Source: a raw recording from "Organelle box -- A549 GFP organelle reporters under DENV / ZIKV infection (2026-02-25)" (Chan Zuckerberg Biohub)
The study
Live A549 human lung adenocarcinoma cells, each well carrying one GFP-tagged organelle marker (EDC4, MAP1LC3B, NCLN, ATP1B3 or GOLGA2), were imaged in 3D under Dengue infection, Zika infection or no infection (two control wells).

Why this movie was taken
It is one of nine fields of the Dengue-infected EDC4 well (C1), in a collection made to compare organelle markers across conditions; it was not chosen for what it shows. Left: GFP-tagged EDC4, a P-body marker, as the archive's maximum projection, which may not span the cells' whole depth. Right: label-free phase reconstructed from brightfield, one plane of the same field. Spinning-disk confocal, 0.352 µm per pixel. Four frames, at 0, 6, 12 and 18 h after the first; filming began a few hours after virus was added (exact delay and dose not given). No channel reports which cells are infected. Cells can move, divide or detach unseen between frames. GFP is shown at gamma 0.7 with fixed contrast; the brightest parts can saturate. Bleaching, drift and focus are not corrected. Fields of one well may overlap and are not independent replicates.

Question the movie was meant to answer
Do the distribution of the EDC4 signal and the cells' number and shape change over 18 h in a Dengue-exposed well, and if so how?

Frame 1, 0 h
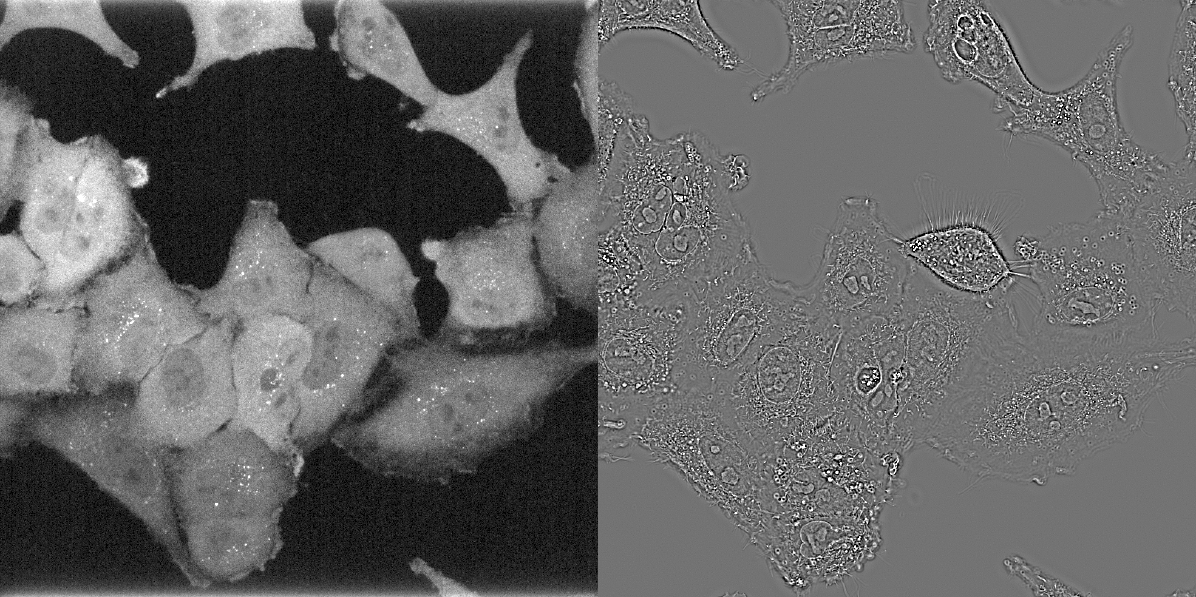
A549 lung epithelial cells are growing as a spread, sub-confluent island with elongated neighbours around open substrate, and most look well attached in this first frame. EDC4 is a scaffold that brings the decapping enzyme DCP2 together with its activators, so that mRNA caps are removed before XRN1 degrades the transcript. It exchanges between a soluble pool and P-bodies, RNA-protein condensates that store or process untranslated mRNA. Both pools appear to be present: EDC4-GFP fills the cytoplasm, is somewhat weaker in nuclei and weakest in what are probably nucleoli, while small puncta sit mostly beside nuclei. Many puncta are probably P-bodies, though their tight perinuclear clustering in some cells leaves room for autofluorescent lysosomes. Puncta number and diffuse level differ widely between cells, so heterogeneity precedes any change filmed here.

Dengue virus replicates its RNA on remodelled ER membranes, and its subgenomic RNA can stall XRN1; in other cells, flavivirus infection has been reported to reduce P-bodies. The experiment asks whether EDC4 redistributes and cells are lost or reshaped. One compact cell bears fine spikes, probably retraction fibres, and another holds a large vacuole-like inclusion that excludes EDC4; neither identifies infection, and this is not a pre-infection baseline.

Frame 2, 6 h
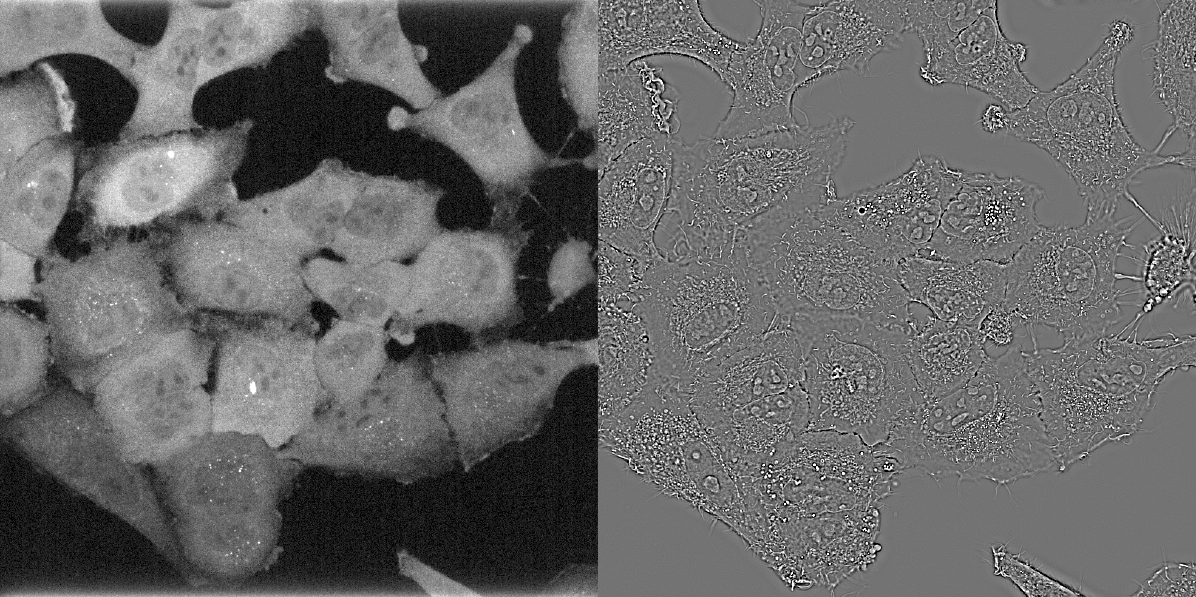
The cells are still migrating, spreading and rearranging contacts rather than showing obvious collapse. Cell cover rises from about 60 to 72% of the field as the island pushes into the open substrate and a neighbour from above reaches its edge. Where one broad cell lay along the lower edge, two cells now meet at a seam, as division would produce, although entry or rearrangement cannot be excluded across six unseen hours. The spiny compact cell is gone from its former place; it may have spread, divided or moved, while another spiny cell now sits at the field's edge. One border cell has a thick, folded, EDC4-bright margin, probably a ruffle whose extra depth holds more soluble protein.

The main EDC4 change is in the puncta: bright ones fall from about 5 to 2 per 1000 µm² of cell, while the diffuse pool dims by less than a tenth. Those left still lie beside nuclei. Two cells hold an unusually large focus, and each lies on a refractile granule, which favours a dense lysosome or engulfed debris over a merged P-body without proving it. One is probably in the cell that held the vacuole-like inclusion. The brightest cell probably came from the bright pair nearby, so its intensity need not mean new expression. Fewer puncta could reflect P-body dissolution, bleaching or focus, so Dengue-driven loss is not established.

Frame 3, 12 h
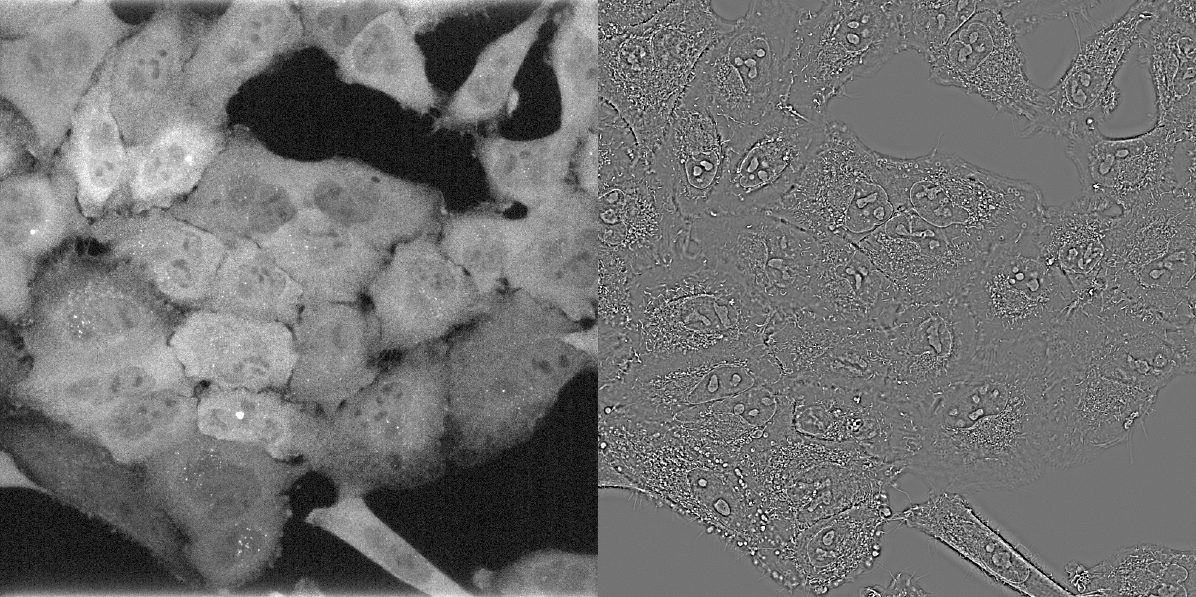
The population is probably proliferating as well as migrating. The single brightest cell at 6 h is replaced by two smaller, equally bright neighbours, which fits daughters sharing its soluble EDC4. Where the other cell with a large focus stood, two smaller bright cells now lie side by side. Mitosis itself was unseen, so arrivals remain possible. Cells have closed most gaps along the upper left and right, raising cover to about 83% of the field, and an elongated cell has reached the island's lower edge. There is no widespread rounding or loss.

The diffuse EDC4 pool is steady or slightly brighter, yet bright puncta fall again, from about 2 to 1 per 1000 µm² of cell. They persist as perinuclear clusters in a few cells, notably one broad cell and the dim pair at the lower edge, so the decline is widespread but incomplete. In both probable divisions only one cell carries a large focus, as expected if an indivisible body passed to one daughter. Dcp1a-marked P-bodies disassemble before mitosis and re-form in the daughters [PMC3534667], so persistence would favour an aggregate or lysosome, although re-formation is possible. Steady diffuse signal makes simple bleaching of all EDC4-GFP a poor explanation for the fewer puncta, but focus, bleaching of autofluorescent bodies and culture-wide changes remain; infection cannot be inferred.

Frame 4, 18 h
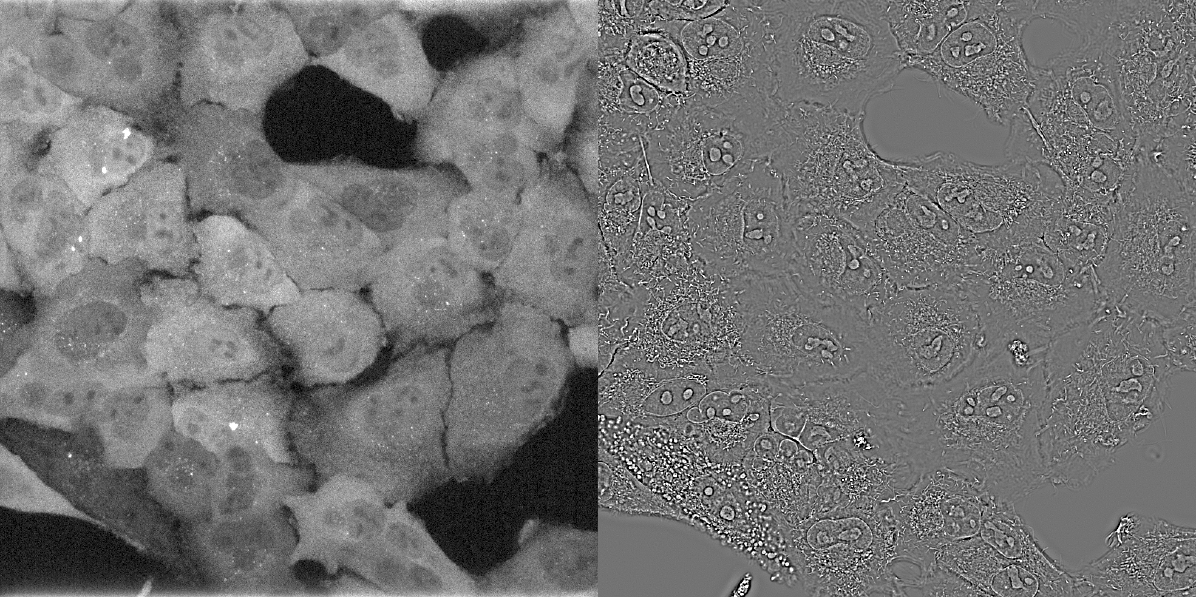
The A549 population is still spreading and packing into a more continuous sheet, now covering about 90% of the field. Cells have narrowed the upper gap from both sides, and where the spindle-shaped cell met the lower edge there is now a broader group with at least two nuclei, from division or arrival. Beside it, the upper of the two dim cells is replaced by two equally dim cells with a border between them, probably its daughters. Central cells look more compact, with clear seams between them, as crowding would produce. One compact cell at the upper left has a strongly refractile rim and may be rounding. Death remains limited at most: a few refractile clumps could be fragments of dead cells.

EDC4 stays mostly cytoplasmic. Small puncta remain beside some nuclei, but bright ones stay sparse, about 0.8 per 1000 µm² of cell, so P-bodies are reduced in visibility rather than wholly absent. The large focus in the lower bright cell persists. A bright upper-left cell now has several large foci, as does a neighbour, which weakens my idea of a single indivisible body; aggregation, P-body enlargement or lysosomal autofluorescence all remain possible.

The EDC4-dim lower-left cell is now packed with refractile vesicles, the latest step of a build-up under way since the first frames, probably of lipid droplets or vacuoles. An equally vesicle-packed, EDC4-dim cell occurs in an uninfected control field, so this appearance does not require infection.

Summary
EDC4 gathers DCP2 and its activators to remove mRNA caps, and it exchanges between cytosol and P-bodies. At 0 h, EDC4 in these A549 cells was mostly diffuse, with puncta beside many nuclei and marked differences between cells. Over 18 h the cells migrated, spread and probably divided, turning a loose island covering about 60% of the field into a nearly continuous sheet covering about 90%. At 6 h two cells held an unusually large focus. By 12 h smaller neighbouring cells stood where those two had been, as division would produce, though no mitosis was caught. By 18 h the upper gap had narrowed and central cells were packed along clear seams.

EDC4 stayed largely cytoplasmic and its diffuse level changed little. Bright puncta became about five- to sixfold sparser, mostly in the first 12 h, while a few cells carried large foci. One EDC4-dim cell steadily filled with refractile vesicles. Widespread rounding or detachment was not seen.

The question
Yes for change, no for a Dengue effect. Nuclei in view rise from roughly 23 at 0 h to roughly 43 at 18 h (edge cells make this approximate), by division, entry or both. Shapes change from spread or elongated cells around gaps to more compact, polygonal ones; crowding is sufficient to explain this. Four uninfected fields, two from each control well, also fill in.

EDC4 keeps its diffuse cytoplasmic pattern in all four frames. Bright puncta fall from about 5.0 to 1.9, 1.0 and 0.8 per 1000 µm² of cell at 0, 6, 12 and 18 h; the last two values approach the detection noise. The same count falls from 5.5–6.3 to 0.3–0.9 in the four uninfected fields and from 6.8 to 1.1 in another Dengue field. The decline is therefore shared with uninfected cells and is not evidence for Dengue-driven P-body loss. Diffuse signal drops by only about a tenth, so whole-pool bleaching alone explains it poorly; culture time, crowding, light exposure, focus or bleaching of autofluorescent bodies could. With no infection marker and few fields, an effect in some infected cells is not excluded.

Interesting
1. Large EDC4-channel foci occur in a few, mostly bright cells from 6 h. One appears to persist near the same place to 18 h, although cell identity is uncertain. At 6 h the large foci lie on refractile granules, as does a focus persisting for 18 h in another Dengue field and one in an uninfected field. Dense lysosomes or engulfed debris are therefore favoured over enlarged P-bodies, and infection is not required. Confidence: high that they exist, low to moderate on identity. Test: DDX6/DCP1A and LAMP1 staining, photobleaching recovery and untagged cells.

2. The EDC4-dim lower-left cell accumulates refractile vesicles at every step, most strikingly from 12 to 18 h. Lipid droplets, swollen endosomes or stress vacuoles are possible. An uninfected field holds an equally vesicle-packed, EDC4-dim cell at all four times. Confidence: high for accumulation, low for cause. Test: BODIPY and LAMP1 staining with Dengue NS3 or dsRNA labelling, compared with control wells.

3. At 0 h, two cells hold large vacuole-like inclusions, one of them excluding EDC4; neither is obvious later. The EDC4-excluding one contains refractile material, and a cell of similar brightness in the same place at 6 h holds refractile clumps and a large focus, so engulfed debris may have been compacted. Confidence: moderate for the inclusions, low for their fate. Test: dextran uptake and labelled-neighbour engulfment assays, imaged every few minutes.

